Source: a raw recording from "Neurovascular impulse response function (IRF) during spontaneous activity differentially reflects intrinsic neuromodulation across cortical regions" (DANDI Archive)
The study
The authors image the dorsal cortex of awake, head-fixed mice during spontaneous activity and ask how neuronal activity, haemoglobin signals and release of norepinephrine or acetylcholine relate. Pupil, whisking and body movement track arousal.

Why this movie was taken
It is one of many resting-state recordings, not chosen for its content, so it may be uneventful. Female Thy1-jRGECO1a mouse with GRAB-NE and EEG electrodes; windows over both hemispheres, anterior up (picture may be rotated or mirrored). Left: jRGECO1a, population neuronal calcium; middle: GRAB-NE, norepinephrine; right: total haemoglobin (blood volume). Brighter is more, relative to each pixel's clip median, so grey is not zero signal. Black to white: calcium -7.6 to +12.5% dF/F, GRAB -4.4 to +4.6% dF/F, haemoglobin -2.0 to +2.2 uM. Single cells are not resolved. 0-54 s, 181 frames, 0.3 s apart; in the middle and right panels every other frame is interpolated. Fluorescence is corrected for haemoglobin absorption, but vessel artefacts can remain; motion and bleaching are uncorrected. No stimulus. Recorded separately: pupil about 42-45% of eye diameter until 12 s, peak 64% at 24-26 s, 38% at the end; body movement highest at 20-24 s. Spatial scale not recorded.

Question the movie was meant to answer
How do calcium, norepinephrine and blood volume vary over time and across cortex at rest, and does their relation change with arousal?

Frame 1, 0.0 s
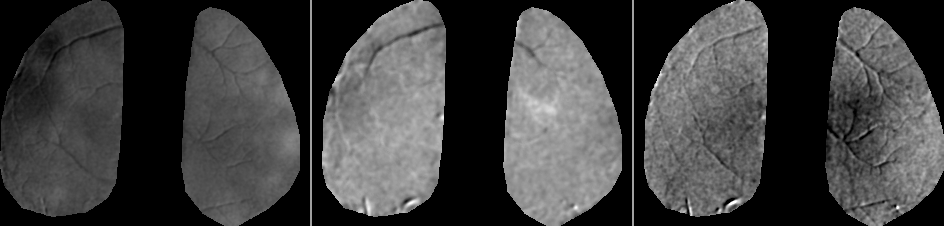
The two dorsal cortical hemispheres of this awake mouse are in a quiet, low-arousal state. The separately recorded pupil is small, and population calcium sits slightly below its clip median over most of both windows. It is lowest in the anterolateral cortex of the hemisphere shown close up and a little higher along the lateral edge of the other.

jRGECO1a, expressed from Thy1 mainly in excitatory pyramidal neurons, reports their summed spiking and dendritic and axonal calcium. GRAB-NE reports extracellular norepinephrine, released by widely branching locus coeruleus axons. Total haemoglobin follows blood volume, set largely by the tone of pial and penetrating arterioles. In other work, local activity dilates arterioles within about a second or two, whereas norepinephrine rises with arousal and can constrict them, so the two influences may compete.

GRAB-NE is modestly above its median almost everywhere, with a brighter patch in one hemisphere. With bleaching uncorrected, this need not mean high norepinephrine. Blood volume is mildly low, most clearly in medial cortex; the sharp dark branches follow surface vessels and could partly reflect small movements rather than vessel constriction.

The recording will test whether these signals stay coupled when the animal spontaneously becomes aroused.

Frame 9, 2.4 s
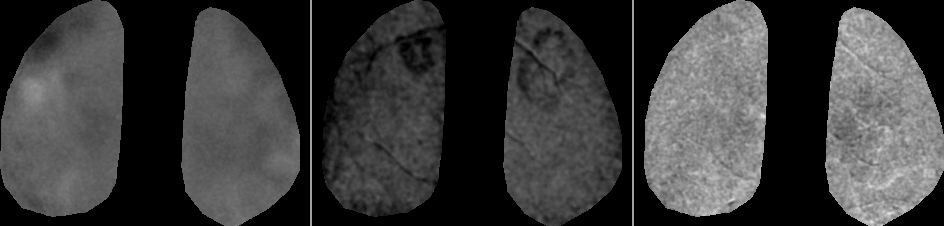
A brief burst of population spiking arose in lateral cortex of the hemisphere on the close-up side. jRGECO1a calcium rose focally by about 0.9 s, stayed high at 1.2 s, had largely faded by 1.5 s, and a weaker focus returned nearby at 2.4 s. With the opposite lateral cortex low, this looks like unilateral spontaneous activity rather than a brain-wide arousal event.

Blood volume first dipped, deepest around 1.2 s in medial cortex of the other hemisphere, then rose above its median across both. The delay of about a second fits neurovascular coupling, but the response is far broader than the calcium focus, so shared arteriolar tone probably contributes.

GRAB-NE peaked near 1.2 s and fell everywhere by 2.4 s as blood volume climbed. Falling norepinephrine could relax arterioles, but vessels that stood out bright turned dark, so residual haemoglobin absorption may explain part of this opposition. The anteromedial rings may mark uneven sensor expression.

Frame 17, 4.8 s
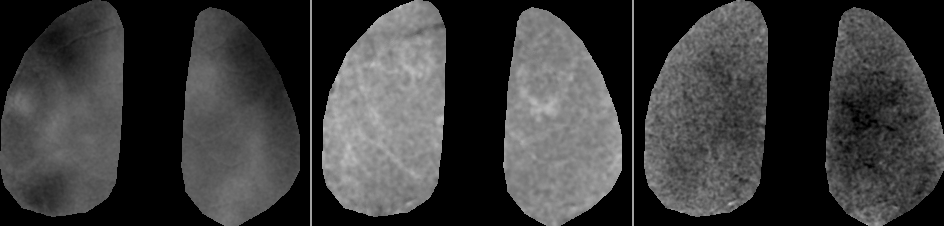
Lateral cortex in both hemispheres fired a brief, nearly synchronous burst after a weaker, widespread rise. jRGECO1a calcium crept up in central and medial cortex of both sides from 2.7 s and reached lateral cortex by 3.6 s. It became focal along the close-up side's anterolateral cortex by 3.9 s, was strong at roughly matching lateral sites on both sides at 4.5 s, and had largely collapsed by 4.8 s, leaving anterior cortex low. Unlike the earlier one-sided focus, this symmetry suggests callosal or shared thalamic drive, probably through sensory areas, though no stimulus was given.

Blood volume drifted from its 2.4 s high to about its median by 3.6-4.2 s, then dropped in both hemispheres within the 0.6 s step that spans the burst, lowest in far medial cortex. Such a prompt, widespread fall is not a dilation evoked by the burst; that should come later.

GRAB-NE climbed almost uniformly as blood volume fell, repeating their opposition in a cycle of a few seconds. A small norepinephrine pulse constricting arterioles could explain this, but the pupil stays small, and the vessels and anteromedial rings that were dark now stand out bright, so residual haemoglobin absorption remains a serious alternative.

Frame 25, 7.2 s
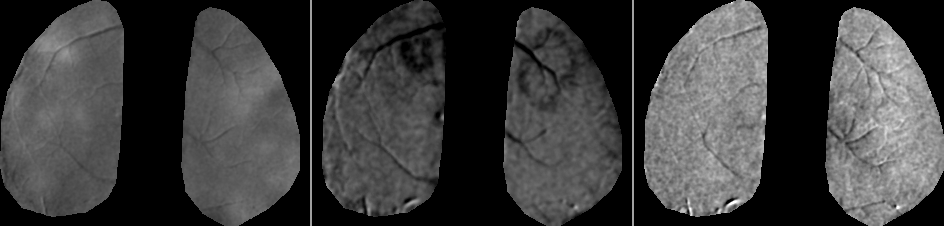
Both hemispheres first paused, then fired again: jRGECO1a calcium fell broadly at 5.4 s, the deepest low so far and strongest in the lateral areas that had just burst, as after a synchronous discharge that leaves the network briefly quiet. Sensory or motor areas in anterolateral cortex then probably fired another spontaneous burst together. Calcium rose at small, roughly matching anterolateral foci by 5.7 s, was strong and wider on the far side and weaker on the close-up side at 6.0 s, gave way to diffuse, more medial activity at 6.3 s and had faded by 6.6 s. This second bilateral, unequal burst again fits callosal or common thalamic drive.

Blood volume was recovering by 5.1 s, passed its median around 6.0 s, dropped clearly again at 6.6 s and is now highest in far lateral cortex. Arteriolar dilation after the 4.5 s burst is plausible, but the rise is widespread and not smooth.

GRAB-NE mirrors even that dip without visible delay, favouring residual haemoglobin absorption over a norepinephrine cycle. From 6.9 s, vessel outlines sharpen in all three signals, calcium included, so the brain probably shifted slightly; vessel contrast is therefore not evidence of absorption alone, as I implied earlier.

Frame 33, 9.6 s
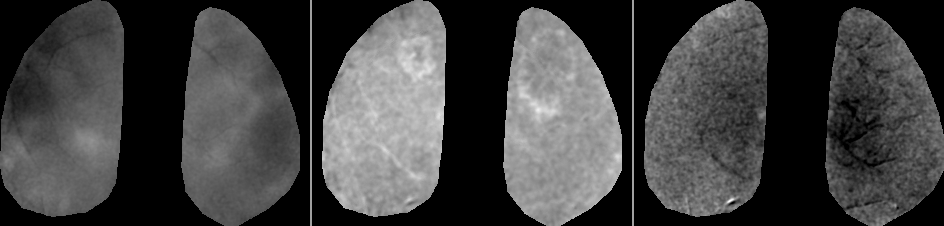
Lateral cortex on the close-up side fired its strongest burst so far, largely on its own. jRGECO1a calcium rose focally by 8.1 s and spread along the anterolateral edge until 8.7 s, with no comparable far-side partner. By 9.3 s the site had dropped below its surroundings, perhaps a brief silent period after synchronous firing, while smaller foci appeared anterior to it and in far anterolateral cortex. At 9.6 s weak activity remained posteromedially.

Blood volume fell broadly from about 8.4 s, first in far medial cortex, and is now low in both hemispheres. No local dilation at the burst site is evident yet.

GRAB-NE rose everywhere as blood volume fell, and its anteromedial rings switched from darkest to brightest. Absorption should change fluorescence by a similar fraction whatever the sensor level, so if the rings mark stronger expression, they favour a partly genuine norepinephrine rise, and my earlier preference for absorption was too strong. The lack of visible delay still leaves both possible.

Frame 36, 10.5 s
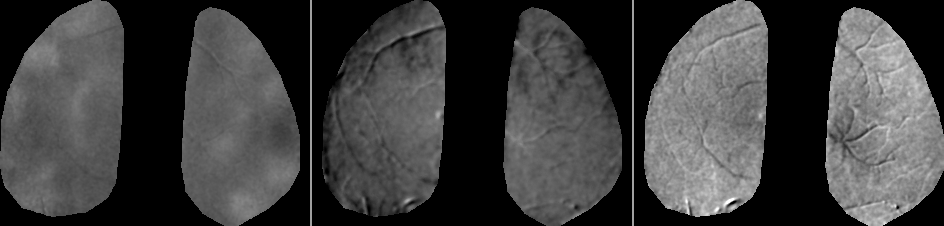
Cortical activity has shifted from the lateral burst site toward central and posterior cortex, but at a low level. The close-up side's lateral cortex stayed depressed in jRGECO1a until 10.2 s, while central to posteromedial areas of both sides stayed closer to their median, with only weak patches. By 10.5 s the burst site had largely recovered, with a new anterolateral focus. A dip of nearly a second fits reduced firing after a synchronous burst, but far lateral cortex, which had no comparable burst, was also low and remains so.

Blood volume rose quickly, lateral cortex leading and far medial cortex lagging. The delay after the 8.1-8.7 s burst suits arteriolar dilation, yet its spread across both hemispheres again implies a shared vascular drive.

GRAB-NE fell almost everywhere within one 0.6 s sampling step, its anteromedial rings fading. In brain slices the sensor takes many seconds to lose half its response after a norepinephrine puff (PMC10272411), so such a drop is too fast for clearance and unbinding, and absorption or motion probably contributes: paired light-dark vessel edges peaked near 10.2 s, suggesting brain displacement.

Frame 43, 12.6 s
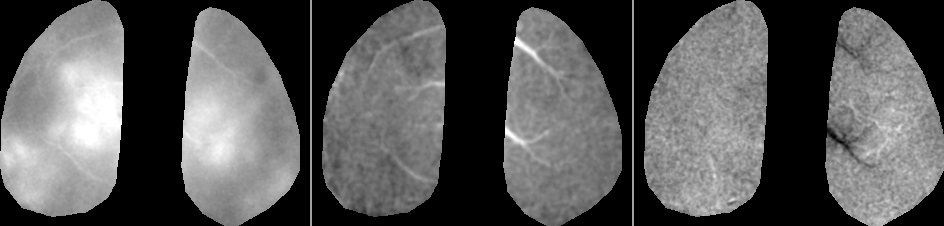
Medial and posteromedial cortex of both hemispheres has switched into strong co-activation as the animal becomes aroused: the separately recorded body movement rises from 12 s and the pupil, small until then, begins to dilate. jRGECO1a calcium was near its median at 10.8 s, rose in medial and posterolateral patches from 11.1 s, formed shifting foci by 12.0 s, then merged into a broad medial domain, brightest on the close-up side, at 12.6 s. This builds over more than a second, unlike the earlier brief lateral bursts, while that side's anterolateral cortex stays comparatively quiet. Ascending arousal or movement-related input to medial areas is a reasonable guess.

Blood volume fell from its high by 11.4 s, then edged up to slightly above its median; the calcium rise is too recent for a clear matching dilation.

GRAB-NE was still low at 11.4 s and climbed by about 1% until 12.6 s although average blood volume rose slightly. The usual opposition has therefore broken, which favours genuine norepinephrine release as the pupil starts to dilate, although far-side medial vessels, bright in GRAB-NE and dark in haemoglobin, still suggest absorption or motion there.

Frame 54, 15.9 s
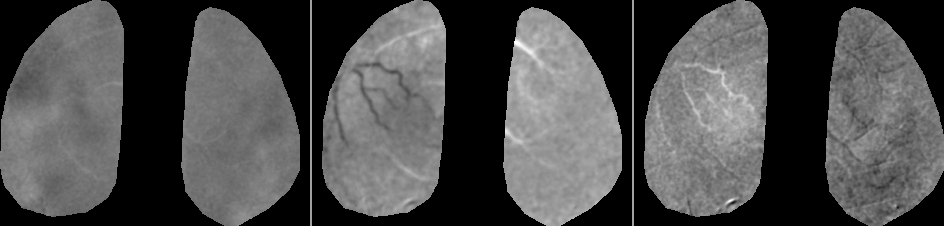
The medial burst has wound down and set off the clearest local hyperaemia so far, while the separately recorded pupil widens to about 58%. jRGECO1a calcium peaked near 12.9 s and subsided gradually: it was still well above its median at 14.4 s and only slightly above it at 15.9 s. Activity thus lasted about four seconds, and coming with body movement at 12-14 s it looks like the first step of the arousal episode rather than another resting burst.

Blood volume rose from 13.2 s and peaked around 14.4 s over a similar central-medial territory, about 1.5 s after the calcium peak. The branching tree that brightened is probably pial arteries, dilating as upstream supply to the active tissue. By 15.9 s the far side has fallen below its median while close-up-side arteries remain dilated.

GRAB-NE dropped along those same branches, a shape norepinephrine would not take, so residual absorption by the enlarged vessels dominates there. The anteromedial rings darkened only in step with their surroundings. From 15.6 s GRAB-NE is at or above its median although close-up-side blood volume is still raised, a state that before 11 s went with clearly low GRAB-NE; norepinephrine has therefore probably risen.

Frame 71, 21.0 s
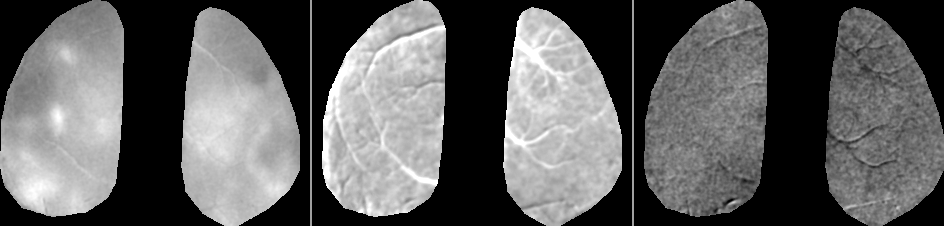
The cortex is in an aroused state, with the separately recorded pupil already at 56-59%, and broad activation is building again. (I keep "close-up side" for the hemisphere whose arteries were dilated at 15.9 s.) Lateral cortex on both sides, mainly close-up, fired at 16.5-16.8 s, then jRGECO1a calcium fell nearly everywhere by 17.4 s. From 18.0 s activity returned across central-medial and posterolateral cortex; apart from a brief sag at 19.8 s it persisted, strengthening by 21.0 s with compact foci on the close-up side. The rise began before the separately recorded peak movement of 20-24 s, though movement was already somewhat raised, so movement preparation, ascending arousal or limb and whisker feedback may contribute.

Blood volume dropped sharply at 16.8 s, rebounded above median by 18.0 s, then declined despite continuing calcium activity.

GRAB-NE opposed the first swing, but at 21.0 s it is strongly raised while blood volume is only mildly low, whereas the same blood volume before 11 s went with GRAB-NE near its median. This mismatch favours genuine norepinephrine release, which could restrain dilation. Bright vessels in GRAB-NE and paired light-dark haemoglobin edges show that absorption and motion still contaminate its size.

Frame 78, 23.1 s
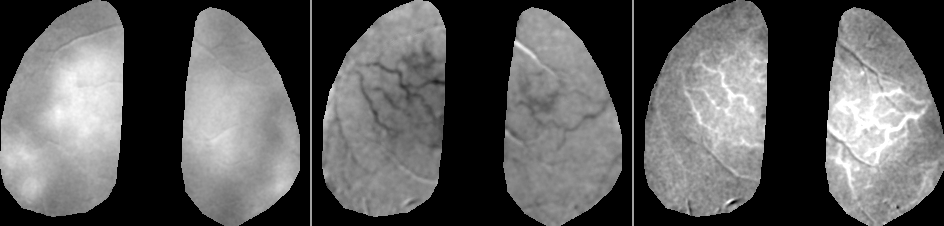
Central and medial cortex of both hemispheres fired the strongest burst so far, during the separately recorded movement peak, and surface arteries then dilated. jRGECO1a calcium surged medially by 21.6 s, spread laterally and anteriorly through 22.5 s, and was easing by 23.1 s. Movement commands, limb feedback and ascending arousal could all contribute.

Blood volume crept up in the tissue by 21.6 s, and branching vessels, probably pial arteries, stood out by 22.2 s and brightened thereafter. Smooth vessels draining toward the midline, probably veins, stayed dark, as expected if arteries respond first. A lag of about 0.6-1.2 s fits neurovascular coupling. Calcium is slightly stronger on the close-up side but dilation is larger on the far side, the reverse of the 14.4 s response, so coupling is not simply proportional.

GRAB-NE lost much of its widespread elevation by 21.6 s, too fast for clearance, so motion or absorption shaped the 21.0 s peak. It nevertheless stayed above its median until about 23 s while blood volume was raised, which in the quiet period went with low GRAB-NE, so released norepinephrine probably persists. Its dark medial branches match the arteries, indicating residual absorption that partly masks it.

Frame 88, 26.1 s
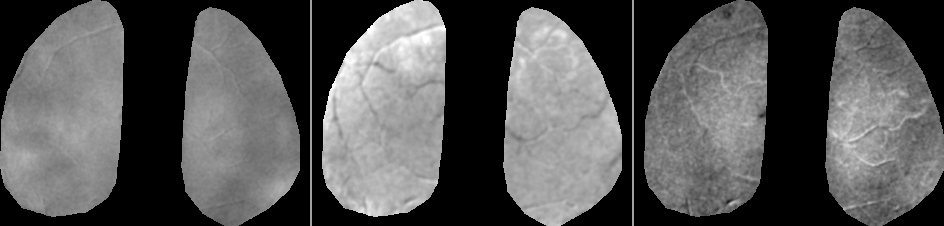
The movement-related cortical activation flared once more and then subsided, and its hyperaemia receded. jRGECO1a calcium stayed broad through 24.0 s, rebounded at 24.6-24.9 s with central-medial and posterolateral foci on the close-up side and a posterolateral partner on the far side, and had dropped by more than half by 25.8 s. At 26.1 s it is still about 3% above its median, so the cortex is quietening rather than silent. Limb or whisker feedback as movement ended could explain the foci.

Blood volume peaked near 24.0 s, when far-side tissue brightened diffusely between its arteries, as expected if dilation fills the capillary bed. It began falling by 24.6 s, despite those calcium foci, and medial arteries kept the longest excess.

GRAB-NE was lowest at 24.0 s, when blood volume was highest, then rose broadly and stayed high from 25.2 s, around the separately recorded pupil peak. At 26.1 s it is raised even in medial cortex where blood volume remains above median. Absorption alone explains that poorly, so norepinephrine release is likely and could be constricting arterioles, although dark arteries and paired vessel edges show contamination.

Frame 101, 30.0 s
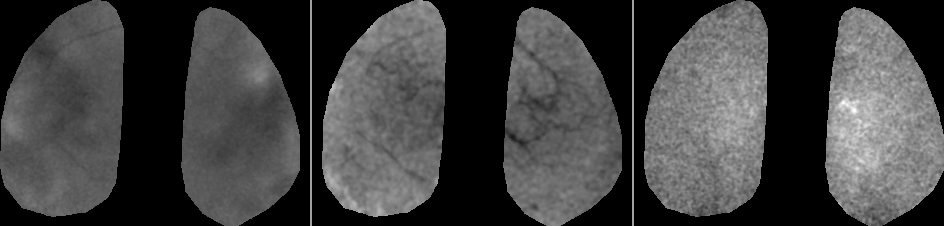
The cortex is coming down from the movement episode: population spiking has dropped below its median and reverted to brief lateral bursts, while a prolonged norepinephrine-like signal fades. jRGECO1a calcium burst strongly at 26.7 s in anterolateral cortex of the close-up hemisphere, with only a weak opposite partner. A broad low followed by 28.2 s, with weak central-medial patches, then an opposite anterolateral focus at 30.0 s.

GRAB-NE peaked around 26.7-27.3 s, its anteromedial rings brightest, and declined gradually through 29.4 s. Outlasting the calcium, this slow decay plausibly includes reuptake of released norepinephrine. Yet other work usually finds norepinephrine leading the pupil, which peaked at 24-26 s, so the hyperaemia may have masked an earlier rise.

Blood volume fell until about 28.2 s, consistent with norepinephrine constriction, reduced activity or both, then recovered, most in the opposite central-medial cortex. GRAB-NE's abrupt fall by 30.0 s, with dark vessels, again suggests absorption or motion.

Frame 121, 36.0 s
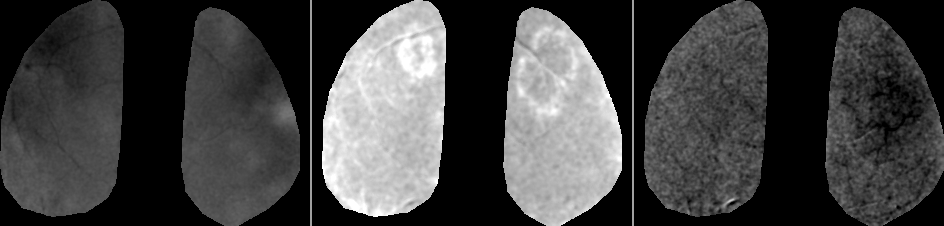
Lateral cortex on the close-up side fired a strong one-sided burst near the end of this interval, before population spiking fell to one of its lowest levels. jRGECO1a calcium rose weakly in lateral bands of both hemispheres at 30.9 s and broadly on both sides at 32.7-33.0 s, when the separately recorded body movement briefly increased. At 35.4 s a close-up lateral focus fired strongly while far anterolateral cortex was deeply low. The focus had gone by 36.0 s, leaving only a weak far lateral one. The pupil is still about 57%, so low spiking here does not mean low arousal.

Blood volume dipped, rose to a peak near 32.4 s with bright far-side vessels, then declined, falling steeply between 34.8 and 36.0 s. Dark far-side branches, probably pial arteries, mark the deepest loss. Reduced activity and norepinephrine could both constrict them.

GRAB-NE again mirrors these swings, reversing too quickly before 31.8 s to be clearance. Its final rise is strongest on the close-up side although blood volume is lowest on the far side, but GRAB-NE moves more on the close-up side in most swings, so this probably reflects sensor strength rather than local release. Allowing for blood volume, the signal is lower than at 21-29 s, consistent with waning norepinephrine.

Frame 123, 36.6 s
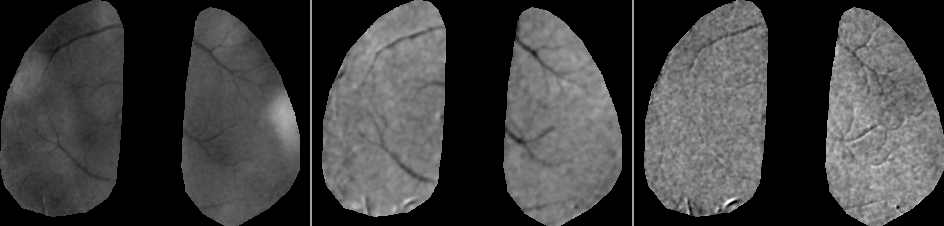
Lateral cortex of both hemispheres fired another brief, unequal burst. The far focus seen in jRGECO1a at 36.0 s thinned into a weak band along that edge by 36.3 s, as close-up-side anterolateral cortex rose. At 36.6 s both sides had compact foci, the far one much stronger. Roughly matching sites again fit callosal or shared thalamic drive, while most other cortex remains low.

Blood volume returned to about its median or slightly above within one 0.6 s step, leaving the far anterolateral tissue slightly behind. So widespread a recovery cannot be a response to the simultaneous 36.6 s burst. Release of shared arteriolar constriction is possible, but paired light-dark vessel edges replaced the dark far-side tree, and vessels sharpened even in jRGECO1a, so brain displacement probably contributes.

GRAB-NE fell to around its median everywhere, losing its rings as vessels darkened. That is too abrupt for norepinephrine clearance, which makes the 36.0 s peak unlikely to have been a norepinephrine pulse; absorption plus motion explains more of it.

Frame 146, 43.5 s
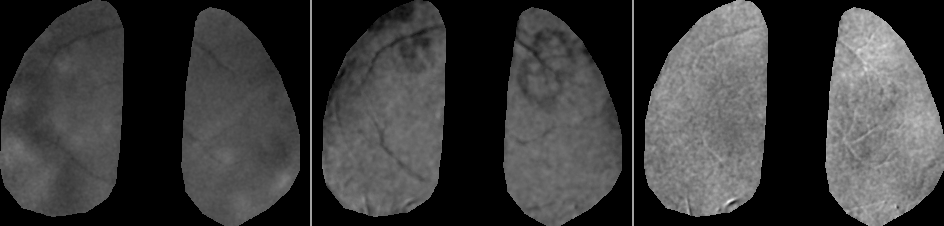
The cortex settles toward rest as the separately recorded pupil shrinks from about 57% to 44%, with population spiking alternating between central and lateral areas of both hemispheres. The far anterolateral focus lingered at 36.9 s, a close-up anterolateral band fired at 38.4 s, and jRGECO1a calcium rose weakly in central to posteromedial cortex at 39.0 s, then in far lateral cortex at 39.9 s. Frontal cortex was deeply low at 41.1 s. Lateral cortex then fired strongly on both sides at 42.3 s and again at 42.9 s, mostly far side, fitting callosal or shared thalamic drive; only small patches remain at 43.5 s.

Blood volume dipped repeatedly, at 37.2, 39.0, 40.2 and 42.6 s, recovering between, and is now rising, most clearly in far lateral cortex while central tissue lags. This lateral bias about a second after the lateral bursts fits neurovascular coupling, but central tissue lagged in some earlier rebounds too, so the evidence is modest.

GRAB-NE mirrored each swing and is now falling, especially along the close-up side's anterolateral edge. Its dark anteromedial rings follow their surroundings with larger amplitude, as stronger sensor expression would give, so they do not show a separate norepinephrine decline.

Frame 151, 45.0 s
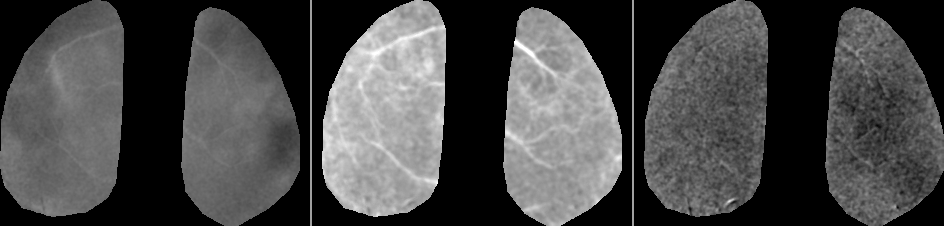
Lateral cortex fired a sequential rather than synchronous burst: jRGECO1a calcium formed a compact far anterolateral focus at 44.1 s, then appeared in close-up-side anterolateral cortex by 44.4 s and peaked there near 44.7 s as the far focus faded. By 45.0 s it had mostly subsided, with far posterolateral cortex low. This order could reflect callosal spread, but staggered common input would look similar.

Blood volume crested at 43.8 s and dropped below its median by 45.0 s, deepest in far central cortex. The fall began before the burst strengthened, so shared arteriolar constriction is more plausible than a response to it.

GRAB-NE reversed from low at 43.8 s to strongly high, mirroring blood volume without visible delay. Its elevation is strongest on the close-up side although blood volume is lower on the far side, but that imbalance recurs in most swings and probably reflects sensor strength, so it does not argue for local release. Some far-side vessels, dark in GRAB-NE earlier, now brighten there while still bright in haemoglobin, so simple residual absorption is insufficient and motion probably contributes.

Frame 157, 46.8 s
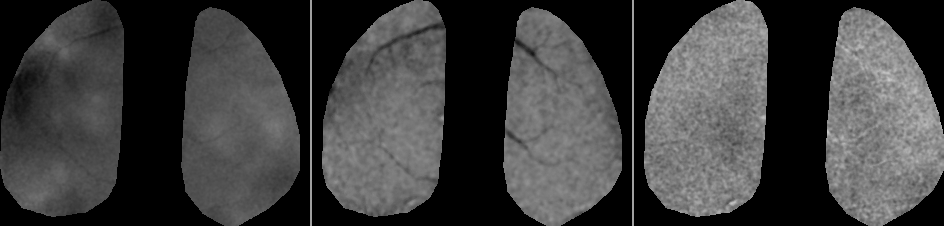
Lateral cortex in both hemispheres fired another paired burst. jRGECO1a calcium emerged as small foci at 45.6 s, was strong laterally on both sides by 45.9 s, then moved anteromedially on the close-up side while a focus lingered along the far edge at 46.2 s. Both lateral areas dropped below their surroundings by 46.5 s, and close-up-side anterolateral cortex is now deeply low. Such local lows fit a silent period after synchronous firing, with weak central and posterior activity remaining.

Blood volume partly recovered by 45.6 s, dipped at 46.2 s around far medial vessels, and now exceeds its median. Lateral tissue leads and central-medial cortex lags about a second after the burst, compatible with neurovascular coupling plus a shared vascular drive, although the same order can follow weak lateral activity. Paired vessel edges make brain displacement likely during the dip.

GRAB-NE lost its 45.0 s elevation within 0.6 s, too abruptly for norepinephrine clearance. Yet it rose only slightly during the far-side dip, so simple absorption does not explain everything.

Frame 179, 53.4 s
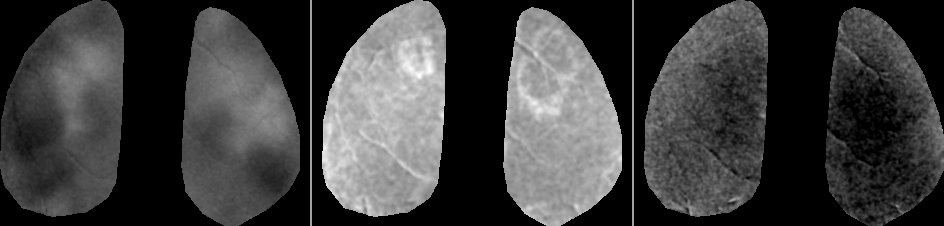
The cortex ends the recording in low arousal, the separately recorded pupil at 38%, with patchy population activity alternating between bursts and lows. jRGECO1a calcium was low in anterolateral cortex of both hemispheres at 48.0 s; lateral cortex fired on both sides at 49.8 s, far side more strongly, and calcium was broadly low at 50.7 s. Anteromedial cortex dropped at 52.5 s, then lateral cortex of both hemispheres fired together at 52.8-53.1 s, the strongest bilateral lateral burst since the movement episode. By 53.4 s central patches on both sides were active while close-up lateral and far posterolateral cortex were quiet. The symmetry again fits callosal or shared thalamic drive.

Blood volume fell, rose, fell, recovered through 52.2 s and is now deepest in far central cortex, despite active tissue nearby. Shared vascular drive therefore outweighs local coupling here.

GRAB-NE mirrors each swing. Vessels dominated at 48.0-48.9 s, as absorption or motion would produce. The anteromedial rings, darkest near 51.6 s and bright at 53.4 s, exaggerate the change around them rather than taking a course of their own, so they mark sensor strength, not separate norepinephrine fluctuations.

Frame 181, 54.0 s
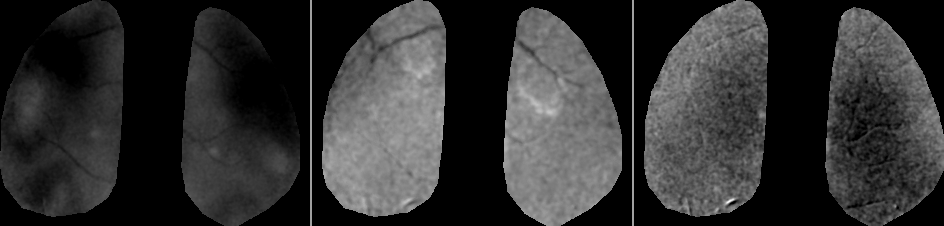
Cortical population spiking dropped abruptly in both hemispheres, probably a bilateral down state of the kind common at low arousal. Between 53.4 and 53.7 s, jRGECO1a calcium fell almost everywhere, to a mean about 5% below its median, reaching the display floor across anterolateral cortex on both sides. By 54.0 s close-up-side lateral cortex had begun to recover and small posterior foci had appeared, all still below median, while far anterolateral cortex stayed deeply low. This patchy recovery argues against a uniform brightness artefact, although sharper vessel outlines make motion a possible contributor.

Blood volume began recovering in lateral tissue but remains lowest in far central cortex. It was already low before the calcium drop, so the drop did not cause the deficit.

GRAB-NE fell broadly and vessels turned from bright to dark, again suggesting absorption or motion, while its anteromedial rings faded more slowly.

Overall, brief lateral bursts at rest gave way to broader medial activation around arousal. Local coupling appeared intermittently beneath shared vascular swings. Fast GRAB-NE swings cannot be read as norepinephrine, but the slower level, allowing for blood volume, rose from about 12 s, was highest at 21-29 s and fell with the pupil.

